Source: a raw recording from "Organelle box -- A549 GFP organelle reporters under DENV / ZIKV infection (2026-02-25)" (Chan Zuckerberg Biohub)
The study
Live A549 human lung adenocarcinoma cells, each well carrying one GFP-tagged organelle marker, were imaged in 3D every 6 h on a spinning-disk confocal in two uninfected wells, one Dengue-virus well and one Zika-virus well. With this marker there are 18 uninfected, 9 Dengue and 9 Zika fields; fields of one well may overlap and are not independent replicates.

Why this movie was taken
It is one of the uninfected fields, a baseline for the infected wells; nobody chose it for what it shows. Left: GFP-tagged EDC4, a marker for P-bodies, as the archive's maximum projection, which may not span the cells' whole depth; gamma 0.7, fixed contrast, brightest parts can saturate. Right: label-free phase of the same field, one plane, reconstructed from brightfield. 0.352 µm per pixel. Only 4 frames, at 0, 6, 12 and 18 h after the first frame, so cells can move, divide or detach unseen between frames. No correction for bleaching, drift or focus was added. No virus was added to this well.

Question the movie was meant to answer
In uninfected cells, how do the EDC4-GFP signal, its distribution within cells, and the cells' number and shape compare across 18 h?

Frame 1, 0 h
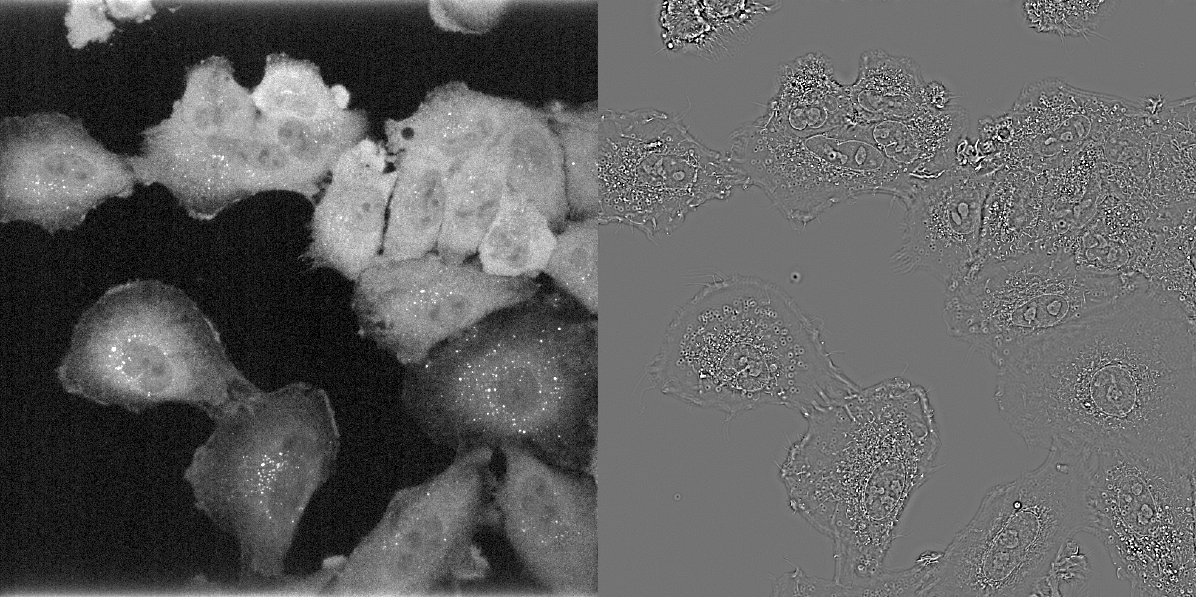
These A549 cells, an alveolar-type epithelial cancer line, are in their baseline state, with EDC4 divided between a diffuse cytoplasmic pool and discrete foci. From other work, EDC4 is a tetrameric scaffold thought to recruit the decapping enzyme DCP2 and its cofactors, so that mRNAs can lose their 5′ cap and be degraded; human DCP1 seems to act by passing on stimulation from other enhancers (PMC13103063). P-bodies are condensates of these proteins with translationally repressed mRNA. They exchange material with the cytosol and grow or shrink with the supply of untranslated mRNA. West Nile virus reduces P-body number and size in HeLa cells, and dengue draws P-body proteins to its replication sites (PMC5309953), so this virus-free well shows how much the foci vary without infection.

The cells are mostly flat and attached, joined in epithelial islands with ruffled or spiky free edges, and the phase image shows intact nuclei with prominent nucleoli. Foci cluster mainly around nuclei and differ strongly between neighbours: the broad, thin cell below the main island has dozens, while many packed cells have few, faint ones. Its dim diffuse signal probably partly reflects thinness, since compact cells look brighter throughout, but thinness does not explain its foci: two equally dim cells at the lower edge have few. Nucleoli appear as dark gaps in the diffuse signal. Some puncta in granule-rich cells could be autofluorescent lysosomes. A few compact, bright cells may be rounding for division or detaching; one frame cannot tell.

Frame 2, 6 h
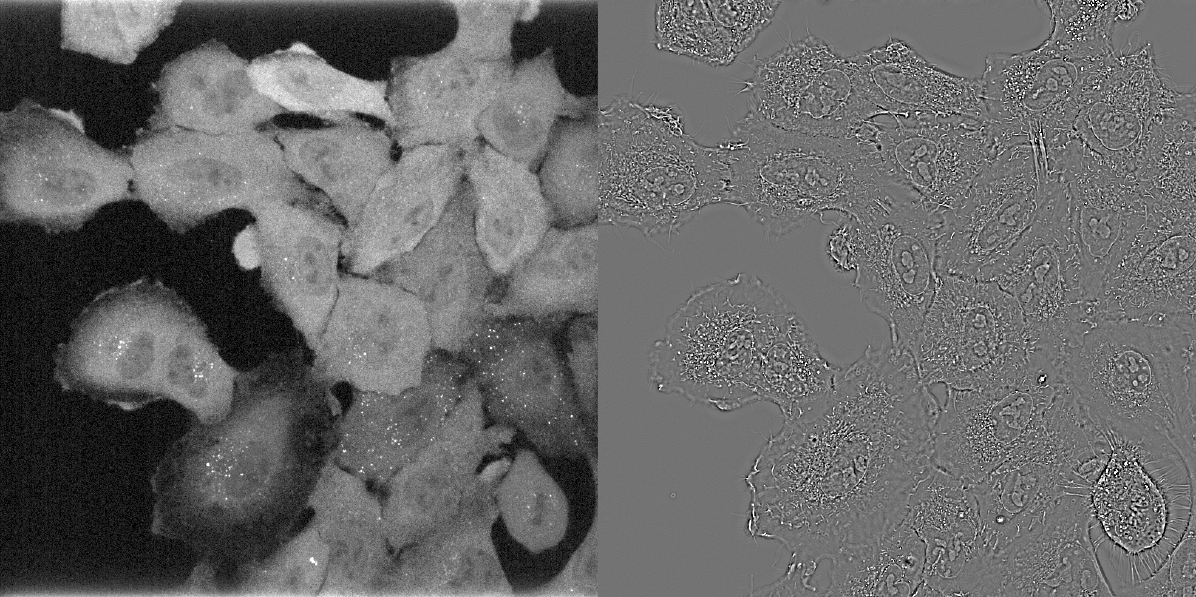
The A549 cells have spread and rearranged into a more continuous sheet, covering about 72% of the field against 58% before. The upper and right-hand islands now meet along tight borders with small remaining gaps, and cells fill much of the lower gap. Migration, division or both could account for the added cells; six hours hides which.

A cell at lower right is probably in mitosis. It has drawn in its body, leaving retraction fibres all around, and no nuclear outline is visible. Instead EDC4 is excluded only from one compact bar, about 11 by 4 µm, and is as bright beside it as elsewhere in the cell. That is what condensed chromosomes on a metaphase-like plate would do after the nuclear envelope breaks down, although no chromatin marker confirms it. A few foci remain near the bar, so dissolution of P-bodies does not look complete here. The granular cell facing the gap had one obvious nucleus and now occupies a patch with two, each with its own focus cluster, perhaps from a division, though a binucleate or overlapping neighbour is possible.

P-body heterogeneity persists, with dim, spread cells still carrying many foci and most packed cells few. The foci have nevertheless become fewer and fainter: the field's brightest foci fall by about a fifth although cells cover more area, and those of the broad thin cell lose about half their summed signal. The median diffuse signal hardly changes, so EDC4 may be leaving condensates. The focus-rich cell beside the broad thin one could be its sister or an arrival. A very bright upper cell, probably the compact one seen earlier, is now elongated and attached, so its brightness did not signal detachment.

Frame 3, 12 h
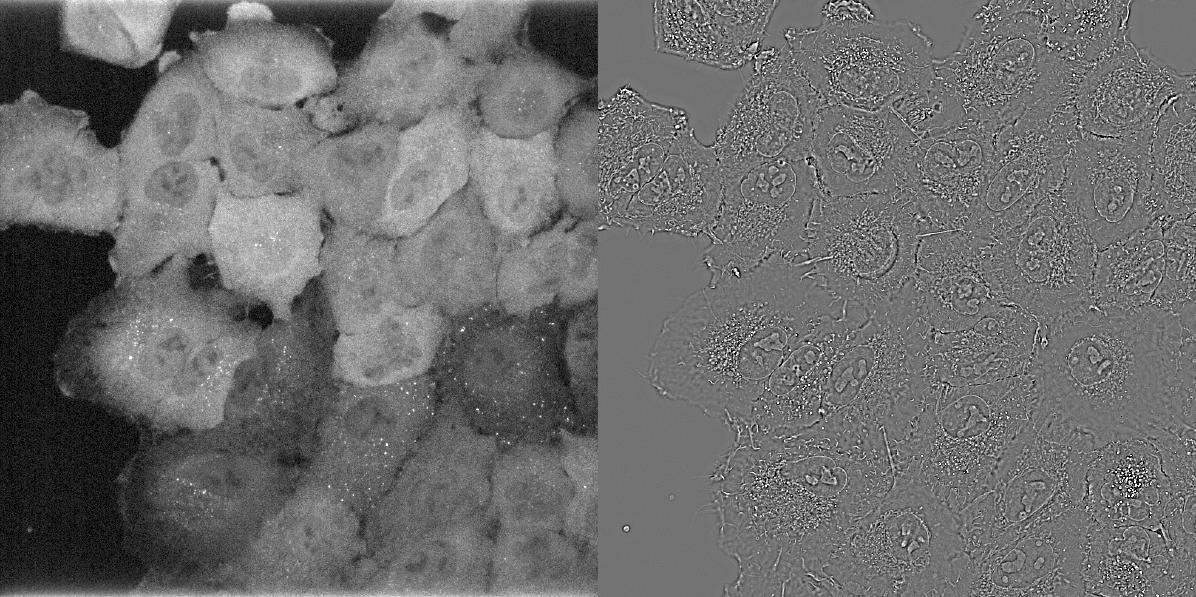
The A549 sheet is closing its largest gap: the granular pair and its neighbours now meet the upper island across much of that space, leaving only small holes. Spreading, migration and probable divisions are moving the culture towards confluence, with cells now covering about 85% of the field.

The retracted cell at lower right is no longer seen. Two compact, granular cells with lobed nuclei now sit there, the expected outcome if that cell completed mitosis, though an arrival cannot be excluded. At the left margin, a cell that showed one nucleus six hours ago is now a patch with two adjoining nuclei and a border between them, probably another division. A second dim, focus-bearing cell has appeared beside the granular pair with diffuse signal close to that of the dim cell below; it may be that cell's daughter. A compact, bright cell has appeared at the former gap's edge. Its large nucleus hardly excludes EDC4 and shows no nucleolar gaps, so it is probably thick there, perhaps beginning to round.

P-body differences outlast this reshuffling: the dim cell right of centre still has scattered foci and the granular pair its clusters, while most packed neighbours have few. The foci themselves keep fading. In the dim cell they now carry only about a quarter of their starting signal, a larger loss than in its diffuse pool. Bright foci across the field are down to roughly half, so cell-to-cell rank is steadier than P-body amount. Foci could also have exchanged or re-formed unseen. A faint border now shows between the pair's nuclei, which favours two cells.

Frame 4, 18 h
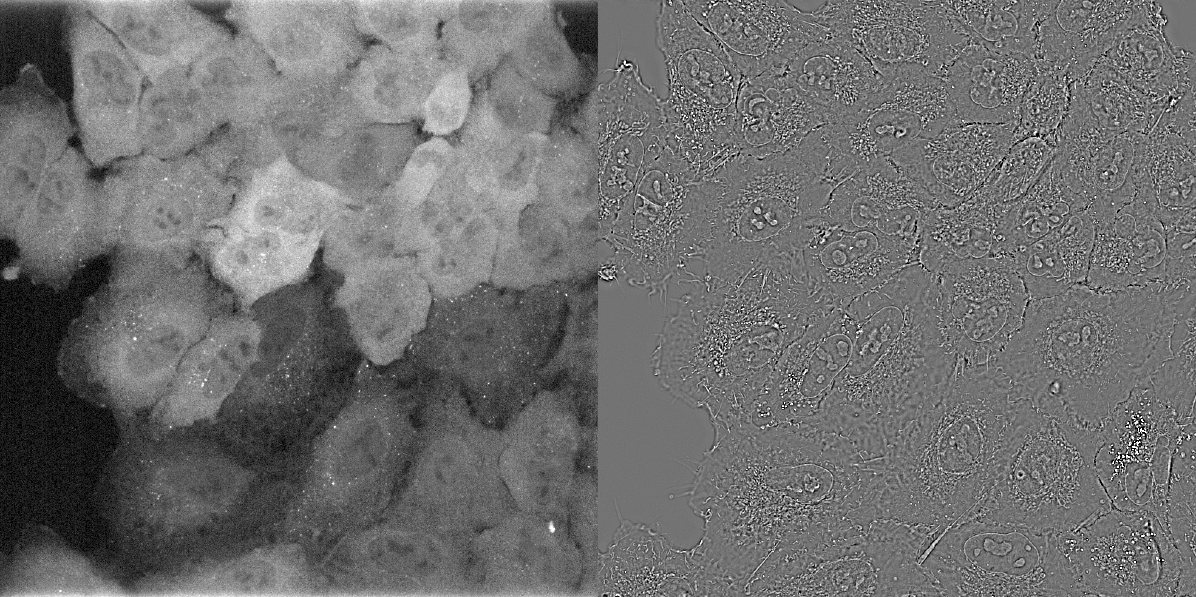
The compact bright cell at the former gap's edge has probably divided. Two similarly bright, attached cells now share its place, each with its own lobed nucleus and nucleoli, which supports the earlier suggestion that it was beginning to round. The brighter foci lie mostly in the lower presumed daughter. In other human cells the related GW bodies are largest and most abundant in late S and G2 and scarce in G1 (PMC4356155), so cell-cycle stage could set this number. Because the earlier bright cell already had a few foci, they may be inherited or newly assembled; the division itself went unseen.

A clear border now separates the granular pair, favouring two cells over one binucleate cell, and the left-margin pair is likewise divided by a sharp border. Two narrow bright cells at upper right may be squeezed neighbours or daughters of the elongated cell that lay near there before.

The sheet is nearly continuous, covering about 91% of the field, with some free edges remaining. P-bodies have continued to fade. The field now shows about a third as many bright foci as at the start, and the dim cell right of centre has lost about three-quarters of its focus signal but only about a fifth of its diffuse signal. The remaining foci are as sharply focused as before, so defocus is unlikely. Bleaching of a freely exchanging pool should dim both alike, so remodelling, perhaps with a smaller supply of repressed mRNA in a crowding culture, is a better guess; slow exchange or a shifted imaging depth remains possible. Over 18 h without virus, cell-to-cell differences partly persist while P-bodies decline, so infected wells must be compared with uninfected cells at the same time.

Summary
EDC4 is a decapping scaffold that moves between a diffuse cytoplasmic pool and P-bodies, condensates holding repressed mRNA. In these virus-free A549 cells, both pools are visible throughout, but the balance shifts away from foci. At 0 h the cells form separate epithelial islands with spiky or ruffled free edges. Foci cluster mainly around nuclei and differ strongly between neighbours. By 6 h the islands have joined along tight borders, and a cell at lower right has retracted with EDC4 excluded only from a plate-like bar, so it is probably in mitosis. By 12 h the sheet has crossed much of the main gap, two compact cells occupy the retracted cell's place, and a one-nucleus cell at the left margin has become two. At 18 h two similarly bright nucleated cells replace one compact bright cell, again suggesting an unseen division. Migration, spreading and probably proliferation move the culture towards confluence, with covered area rising from about 58% to 91%. Bright foci decline at every step, to about a third of their starting number, while the median diffuse signal of cell-covered area falls only about 5%.

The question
The movie answers this partly. All four frames show EDC4 mainly in the cytoplasm, usually with lower nuclear signal and nucleolar gaps. The diffuse signal is roughly stable across the field, whereas P-body foci become fewer and fainter. The dim, broad cell right of centre loses about three-quarters of its focus signal, most of it by 12 h, against about a fifth of its diffuse signal. Three other uninfected fields, from this well and another, lose foci too, so this is not peculiar to one field. Focus sharpness is unchanged, which argues against defocus; bleaching or a shifted imaging depth is not excluded. Differences between cells remain. By eye, nuclei rise from about 20 to nearly 40, but division and entry from outside cannot be fully separated. Cells change from spread islands to a more packed, polygonal sheet, with some free edges left. A fall in P-bodies in an infected well would therefore need a time-matched control.

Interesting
1. P-bodies decline over 18 h without virus, while diffuse EDC4 is nearly kept. Crowding, ageing medium or recovery after handling may change the supply of repressed mRNA, or the most exposed foci may bleach. The decline is fairly sure, the cause unknown. Image some fields only at 18 h, vary seeding density, and stain endogenous DDX6 and DCP1A.

2. The probable mitotic cell at 6 h keeps a few foci, and the two presumed sisters at 18 h look similar in diffuse signal but unequal in foci. P-bodies may partly survive division and be inherited unequally. Confidence is low, since no chromatin marker was used and no division was watched. Image every 5 min with a chromatin marker and compare many sister pairs.

3. At 0 h two of the dimmest, broadest cells carry many foci, but two equally dim cells carry few and some brighter cells, including the granular one, carry many. Thinness alone therefore does not set how many foci are seen; cell-cycle stage or mRNA supply might. In the granular cell some puncta may be autofluorescent lysosomes. Confidence is moderate for the pattern and low for the cause. Measure the focus fraction of total EDC4 in 3D with a volume marker and a cell-cycle reporter, and image untagged parental cells.

